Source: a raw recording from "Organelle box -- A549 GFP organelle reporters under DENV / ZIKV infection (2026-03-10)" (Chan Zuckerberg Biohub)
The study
Live A549 human lung adenocarcinoma cells, each well carrying one GFP-tagged organelle marker, were imaged in 3D every 6 hours on a spinning-disk confocal in two uninfected replicate wells, a Dengue-virus-infected well and a Zika-virus-infected well.

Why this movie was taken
It is one of 15 Zika-well fields with the ACTB marker, collected alongside 16 Dengue and 31 uninfected fields to compare organelles with and without infection; it was not chosen for what it shows. Left panel: GFP-tagged ACTB (actin cytoskeleton), a maximum projection that may not span the whole cell depth, shown at reduced size with gamma 0.7 and fixed contrast; the brightest parts can saturate. Right panel: label-free phase of the same field, reconstructed from brightfield, one plane. Scale 0.353 µm per pixel. Only 4 frames, at 0, 6, 12 and 18 h after the first; filming began a few hours after virus was added, exact delay and dose not given. No channel reports which cells are infected. Cells can move, divide or detach unseen between frames. Bleaching, drift and focus are not corrected; fields of one well may overlap and are not independent replicates.

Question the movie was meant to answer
In a Zika-virus-exposed well, do the GFP-ACTB signal, cell shape or cell number change over 18 h, and if so how, compared with uninfected wells?

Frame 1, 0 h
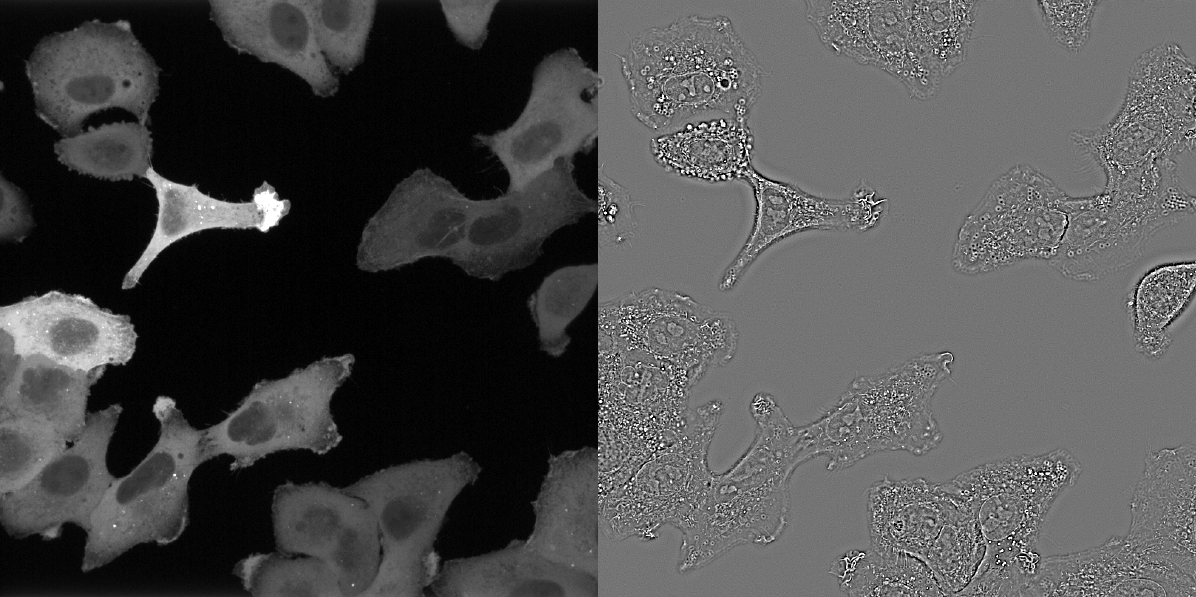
These A549 lung epithelial cells continually cycle β-actin between soluble monomers and filaments, and GFP-ACTB reports both pools. At leading edges, branched filament growth pushes out ruffles and lamellipodia, while contractile bundles and adhesions pull the rear along and hold neighbours together. Zika virus enters by endocytosis and replicates on remodelled ER membranes. In other work, Zika infection gathered actin filaments around the nucleus in one cell line, while another line showed no clear change (PMC10766649), and infection can end in cytopathic death. The experiment therefore asks whether actin, shape or cell number shifts over 18 h.

At this point, a few hours after virus was added, the cells look attached, mostly spread and motile. They sit in loose islands with open substrate between them. Much of the GFP-ACTB is diffuse in the cytoplasm and weaker in nuclei, consistent with a large soluble pool, with few obvious stress fibres. Actin concentrates in ruffled margins, fine spikes and the fringed contact between two neighbours. One slender three-armed cell carries a saturated, ruffling tip, probably a protrusion, though a thick, folded edge would also brighten a projection. Brightness differs severalfold between cells, probably mostly from reporter expression.

The compact cell touching the three-armed one is ringed by small knobs that show in both GFP-ACTB and phase, so they are actin-containing surface blebs rather than vesicles inside it. Uninfected wells of this experiment contain similar knob-rimmed cells at this time, so the rim is not a sign of infection. Nothing here identifies infected cells.

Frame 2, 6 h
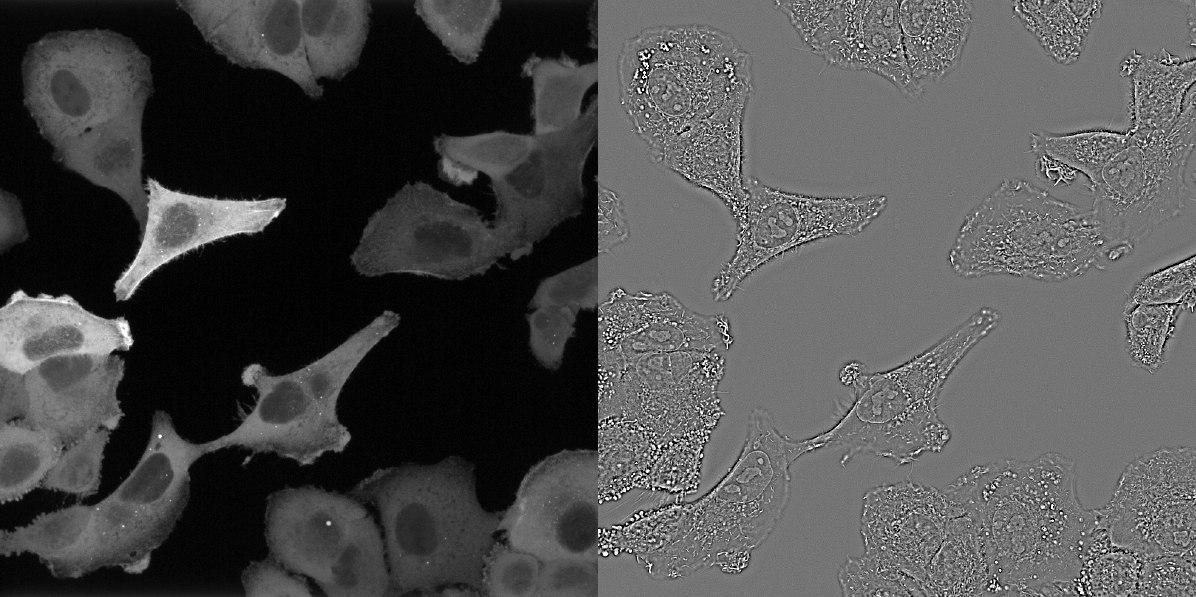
The cells are turning over their actin and moving, and several have probably divided, with no visible collapse. The three-armed cell has lost its saturated ruffle with little net advance of that arm. It has broadened instead, from about 730 to 920 µm², and GFP-ACTB now lines its concave edges and forms straight filaments in the arm, with fine spikes along the margin. This suggests branched protrusive actin gave way to contractile bundles strung between adhesions. The bright island cell nearby now has edge ruffles and an intense tip, so such tips look transient.

Two cells that shared the fringed contact have pulled apart to a thin bridge, narrowing from about 9 to 3.5 µm. The outer one has elongated away, probably dragged taut by its leading-edge traction against surviving adhesion; fine fibres by its flank could be retraction fibres.

The compact, knob-rimmed cell has spread against its neighbour and lost its blebs, so that state was reversible and not a step toward death. Pairs of small cells now occupy places where single larger cells lay, in the bright island, beside the dim pair and at the field edge. Their GFP-ACTB is close to that of the cells they replaced, so division between frames is the likelier source, although arrival is possible. The island pair carries knobbed rims, which may belong to respreading after division. Motility and division like this are also normal for uninfected A549 cells, so no Zika effect is evident.

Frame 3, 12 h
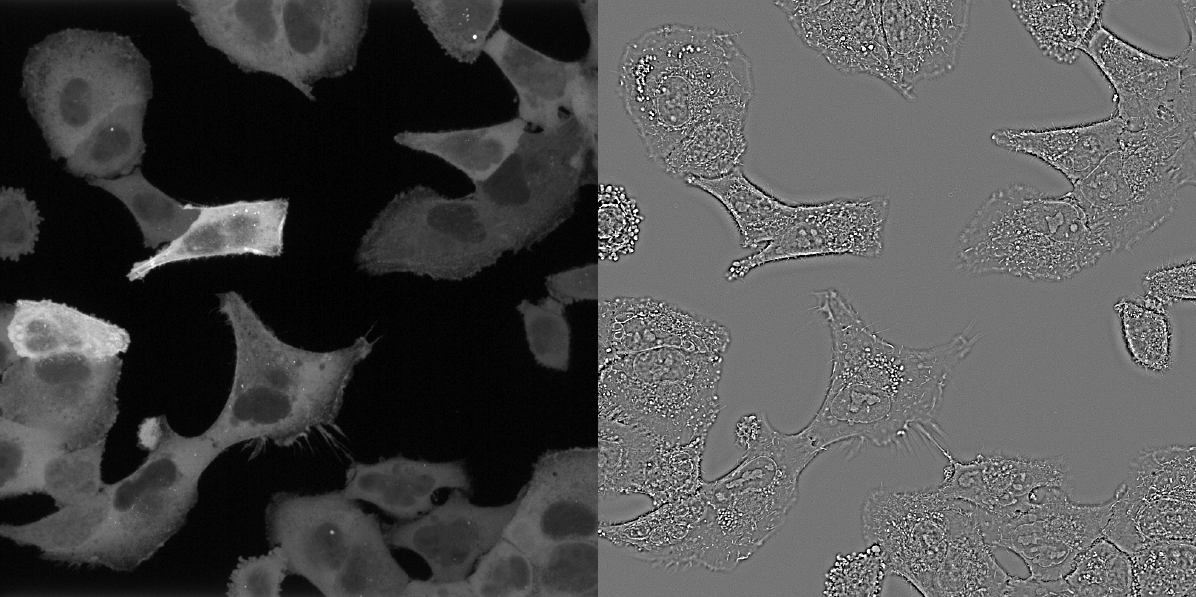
The cells are still remodelling actin and contacts, and one earlier separation has reversed. The thin bridge between the stretched pair has thickened into a neck about 9.5 µm wide, as wide as at the start, so the 6 h pulling apart was not a lasting split. The outer cell has swung traction to a new arm, leaving long spikes on its opposite flank, probably retraction fibres.

The former three-armed cell now has a blunt front edged by a GFP-ACTB bundle, and a narrow bundled tail. It shows two GFP-poor areas, but phase gives nucleoli and a nuclear outline to only one; the other lies in granule-rich cytoplasm, so binucleation is not supported. A dim cell now wedges against it, while another dim cell occupies the former compact cell's place. Both match that compact cell's GFP-ACTB and have about a third of the three-armed cell's, so they are more likely its daughters, though a migrant is possible.

The bright island cell has pulled in. Its GFP-ACTB per area has barely changed, so this is mainly loss of spread area rather than a rise in actin. Phase now shows several smooth, ring-walled compartments at one end, probably vacuoles, which suggests stress beyond ordinary retraction. Compact cells with knobbed rims also lie at two field edges; one of them was smooth and spread at 6 h. Uninfected fields contain such rims too, and around division they may be normal. Most cells remain spread, so no Zika effect is established.

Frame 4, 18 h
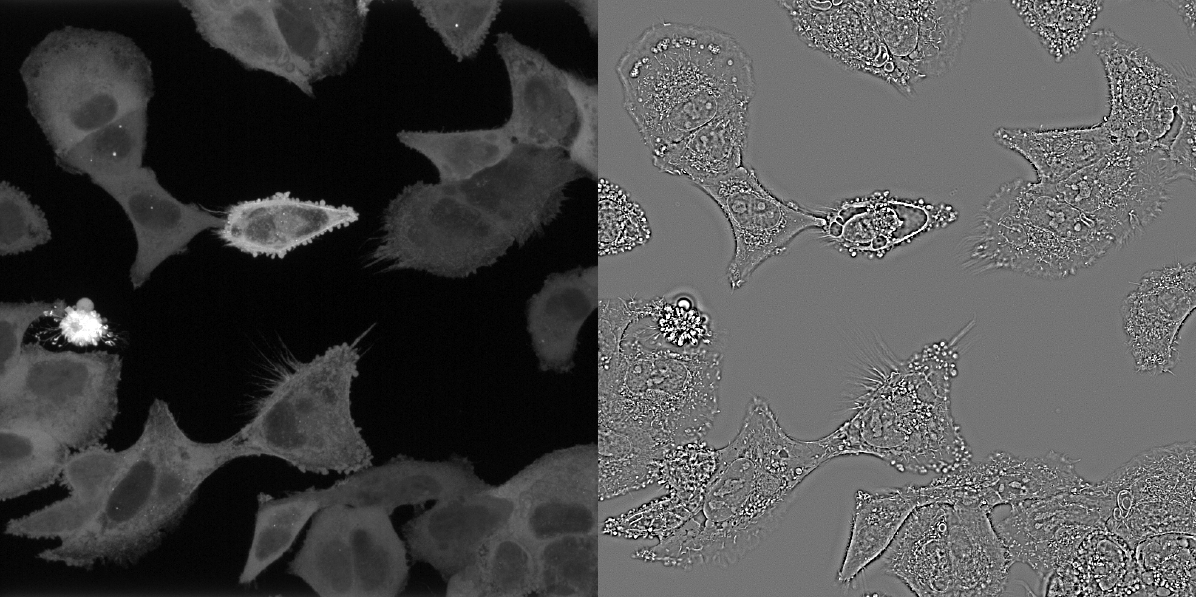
Contraction, blebbing and vacuolation now mark several cells, and one has probably died. Where the bright island cell lay, a knobbly body about 15 µm across with saturated GFP-ACTB sits among beaded fibres, with a large bleb attached. Mitotic cells in uninfected fields are larger and smooth, so death by collapse fits better, making the 12 h retraction and vacuoles its likely prelude. Its projected area fell about fourfold while its summed signal did not rise, so piled-up cytoplasm explains the brightness without new actin, although saturation hides some signal.

The former three-armed cell has shortened into a spindle, drawn back from its dim neighbour to a thin tether, and grown blebs all round, probably where actomyosin pressure lifts membrane off the cortex. This cell has dimmed rather than brightened as it contracted, by about a quarter per area since 12 h. Phase shows a smooth, thick-walled, empty compartment filling one GFP-poor area, with smaller ones beside it, and a grainy, probably nuclear, area opposite. These are large vacuoles rather than a second nucleus. Smaller clusters of ring-walled vacuoles have also appeared in otherwise spread cells elsewhere in the field.

In the stretched pair, the neck has thinned slightly, to about 7 µm; the outer cell withdrew its arm, leaving long retraction fibres, and its rim has blebbed.

Most other cells remain spread. In other work Zika causes ER-derived vacuoles and paraptosis-like death (PMC9555206). Uninfected fields filmed alongside show knobbed rims but no comparable large vacuoles at this time, which makes infection a more plausible cause; without an infection label it remains unproven for any one cell.

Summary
A549 cells convert soluble β-actin into protrusive networks and contractile bundles. Adhesions turn that force into spreading, movement and pulling on neighbours. At 0 h the cells were attached in loose islands, with GFP-ACTB mostly diffuse and enriched in ruffles and spikes; one compact cell had a blebbed rim. By 6 h that cell had respread, the bright three-armed cell had traded its ruffling tip for edge bundles, a neighbouring pair had stretched to a thin bridge, and several cells had probably divided. At 12 h the bridge was broad again, the outer cell had changed its direction of traction, and the bright island cell had contracted and gained vacuoles. By 18 h a small, saturated body with blebs and beaded fibres lay in its place, probably a dying cell. The former three-armed cell had become a blebbed spindle with large vacuoles, and smaller vacuoles had appeared in a few spread cells. Most cells stayed spread and kept remodelling.

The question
Partly. GFP-ACTB shifted from ruffles to bundles in the three-armed cell by 6 h, then marked contracted, blebbing cells by 18 h. The collapsed body brightened, probably because it is thicker; the spindle dimmed. Typical GFP-ACTB per covered area fell about 21% over 18 h, against 5–11% in three uninfected fields, but bleaching is uncorrected and another Zika field fell only about 5%. Cell number rose, from roughly 20 visible nuclei to about 26, despite one probable death; edge crossings make this approximate. Cells came to cover 50% of the field, from 43%. Two other Zika fields gained 3–5 percentage points, while the uninfected fields gained 19–22. Large vacuoles and collapsed bodies appear in Zika fields but not in those uninfected ones, whereas knobbed rims, ruffles and division occur in both. Slower spreading or growth and late vacuolation are therefore associated with the Zika well, but one Zika well, few fields and no infection marker cannot prove cause. In other work, wild-type A549 cells kept their confluency for six days after low-dose Zika (PMC7349056), so death here may depend on dose, strain or clone.

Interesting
1. The two cells brightest in GFP-ACTB at 0 h are the ones that collapsed or blebbed most. Reporter load alone is a weak explanation, because similarly bright cells in an uninfected field stayed spread and apparently divided. It could still add to infection stress. Confidence is low, with two cells. Test initial brightness against fate across all infected and uninfected fields.

2. Vacuoles preceded collapse in the island cell: ring-walled compartments at 12 h, a dying body at 18 h. The spindle, vacuolated at 18 h, may be at the earlier stage. This resembles the paraptosis-like death reported for Zika (PMC9555206). Confidence is moderate that these are vacuoles, low that virus made them. Test with ER, DNA and viral-envelope labels and a caspase reporter.

3. Blebbed rims are not a death sign by themselves. The compact cell blebbed at 0 h had respread by 6 h and was probably represented by two dim cells at 12 h, and a knob-rimmed uninfected cell apparently respread in the same interval. Such rims may belong to the cell cycle or respreading. Confidence is moderate on reversibility, low on cause. Test with imaging every few minutes and a chromatin marker.

